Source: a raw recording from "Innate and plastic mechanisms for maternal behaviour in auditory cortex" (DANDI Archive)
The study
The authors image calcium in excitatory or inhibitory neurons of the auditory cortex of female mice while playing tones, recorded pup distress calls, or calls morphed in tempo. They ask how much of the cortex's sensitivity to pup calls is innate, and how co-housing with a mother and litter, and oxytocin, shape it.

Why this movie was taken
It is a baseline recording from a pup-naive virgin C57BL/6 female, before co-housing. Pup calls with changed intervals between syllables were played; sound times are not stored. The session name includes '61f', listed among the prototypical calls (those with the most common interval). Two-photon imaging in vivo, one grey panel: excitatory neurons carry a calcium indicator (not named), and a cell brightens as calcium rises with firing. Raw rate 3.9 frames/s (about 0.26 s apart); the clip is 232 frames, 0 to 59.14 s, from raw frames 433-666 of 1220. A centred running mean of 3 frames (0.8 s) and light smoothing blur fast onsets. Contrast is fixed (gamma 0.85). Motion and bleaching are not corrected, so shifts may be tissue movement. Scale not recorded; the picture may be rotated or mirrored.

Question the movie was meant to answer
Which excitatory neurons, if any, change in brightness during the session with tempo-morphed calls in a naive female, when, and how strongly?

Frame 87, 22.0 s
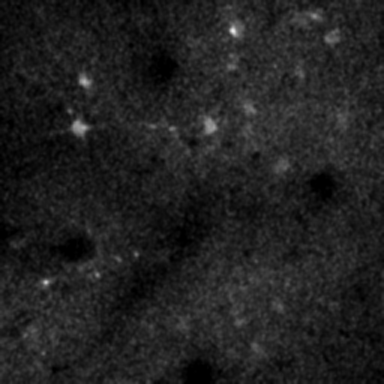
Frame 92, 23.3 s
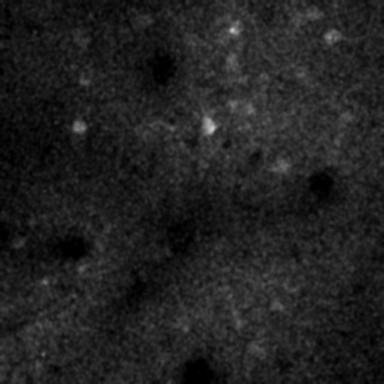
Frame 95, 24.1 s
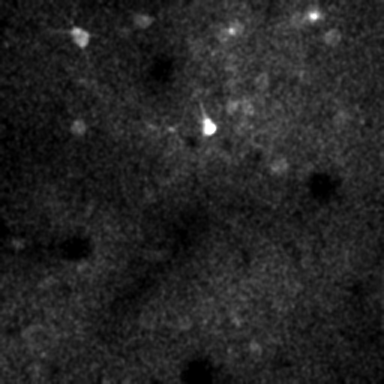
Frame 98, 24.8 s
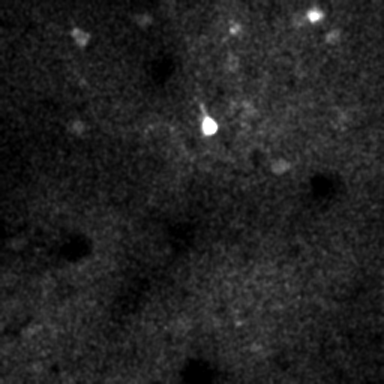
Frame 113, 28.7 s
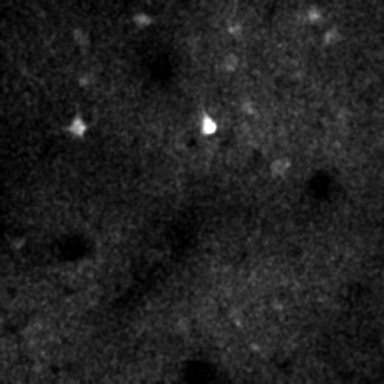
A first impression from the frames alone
A beaded neurite repeatedly lights up shortly before the central neuron gains calcium. The notes record spots on this line at 21.5-22.0 s (before a central rise at 22.5-23.3 s), from 23.0 s (before the main burst at 23.8 s), from 34.3 s while the central soma was at rest (before firing at about 35.6 s), at 40.7-41.7 s as the soma dipped (before refilling at 42.0 s), and from 57.6 s as the soma dimmed (before the rise at 58.6 s). The same places brighten each time, so this is probably one neurite. The lead is roughly 0.3 to 1.3 s. Possible explanations are an active axon passing by or contacting the cell, another neuron sharing a slow drive, or a branch of the central cell with local dendritic calcium before somatic spiking. The lead is too long for one synaptic delay, so it would need summed or network drive. The central cell bursts often, so chance order is a serious alternative, and many of its bursts (4.4, 11.3, 20.5, 46.8, 50.2 s) have no reported beads first. Plane shifts near 23, 34 and 58 s also affect visibility.

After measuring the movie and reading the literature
Fibre flashes do not foretell nearby cell's bursts
Two bright spots on what looks like a thin nerve fibre flash together beside a busy brain cell, but in eight flashes over two recordings they came just before that cell's activity no more often than chance would give.

Fibres of other neurons pass close to any cortical cell, and if they carry a calcium indicator their swellings flash when their own parent fires. The first reader saw flashes on one such fibre and suggested that they foretell bursts of the bright central cell.

First, what came out against that claim or could not be run. The shuffled-control test, which the reader named, does not support a lead: 1 of 5 bead events by start of rise, or 2 of 5 by half-rise, precede a soma rise by 0.3-1.3 s, with 1.3 expected (p = 0.76 and 0.37). A second recording of the same field gives 0 of 3. Pooled, 1-2 of 8. The full 1220 raw frames, sound times, a z-stack trace and the source paper were not available.

The beads are real. Two spots flash together in five events (r = 0.74; seen) and again in the second recording (r = 0.73, three events). They do not follow in-plane shift or image similarity. A third spot placed on the same line fires at other times (r = -0.17).

Several measurements favour the reader and are not hidden: looser windows give 3-4 of 5 (p = 0.09-0.24), and onsets picked by hand give 5 of 5 (p about 0.02). The latter were chosen after seeing the pattern. A perfectly reliable lead would have been found every time, but a lead in 60% of events would be found in only 75% of tests with eight events, so an occasional lead remains possible.

Could processing produce the impression? Averaging 3 frames (5 in the second movie) blurs onsets by about one or two frames, which affects the shortest lags but should not create a lead near 1 s. Clipping of the soma can hide rises (over 30% of its pixels in 33% of main-movie frames). The one-minute excerpt limits the count, and a cell rising 15 times a minute offers many chance pairings.

Best reading, inferred: boutons of an axon whose parent is out of view. It is unlikely to be the central cell's branch, since the beads are dark in many of its bursts and bright once while it rests, or the star cell's, which fires three times without them. Shared slow drive is a serious alternative: in the second recording bead and soma covary (r = 0.43, above all 200 shifts, peaking at zero lag), though not clearly in the main one (r = 0.16, p = 0.21). Nothing here extends beyond one fibre and one cell in one mouse. Active cortical boutons are well known (PMC6664352), so nothing new is left.

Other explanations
1. Shared slow or sound-locked drive, no lead (about 30%). For: r = 0.43 in rec_15981022, above all 200 shifts, broad and peaking at zero lag; one near-simultaneous rise in each movie. Against: r = 0.16, p = 0.21 in the main movie; only 3 events in the second; sound times absent.
2. A presynaptic input that helps drive the central cell (about 4%). For: 5 of 5 with hand-picked onsets. Against: 1-2 of 8 in the claimed window with automatic onsets, 0 of 3 in the second movie.
3. A branch of the central cell with local calcium (about 3%). Against: dark in many somatic bursts, no visible link to the soma.
4. Process of the star-shaped cell (about 2%). For: one shared onset, 21.6 s. Against: three star rises without beads, four of five bead events without a star rise.
5. Movement, focus or processing artefact (about 1%) for the beads: see checks.

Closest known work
PMC6664352 (opened, passages), nearest: review showing that axonal boutons give calcium transients that follow depolarization of their parent, with large differences between boutons. Same: flashing boutons in cortex in vivo. Differs: no bouton-to-nearby-soma lead. Nothing is left as new here once the lead fails.
PMC5614559 (opened, passages): two-photon imaging of thalamic boutons in mouse auditory cortex. Differs: labelled thalamic axons, tuning, no pairing with a soma.
PMC6974354 (not opened, abstract): soma and dendrites of layer 5 cells are highly coupled, against rival 3. Differs: visual cortex.
PMC8387235 (opened, passages): related work on co-housed virgins; passages concern photometry and single units.

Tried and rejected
CORRECTIONS: a check used start times rounded to 0.1 s, which dropped two edge cases; its pooled '1 of 8' for 0.2-1.6 s should be 3 of 8 (p = 0.40). A check's count statistics included zero-amplitude duplicates and were redone. The planted-lead check in a check assumed perfect reliability; a check gives power for partial leads.
REJECTED: spot (141,131) as leader: p = 0.06 with two events in the main movie, p = 0.03 in rec_15981022, where it has no transient above controls (maximum 100 above median, control 99.9th percentile 195). Weak spots at (206,91) and (132,100) are close to noise. In rec_15981022 bead (177,137) matches a soma at (203,168) with r = 0.87, but mostly through one shared event, so it is only a weak positive control for finding a parent.

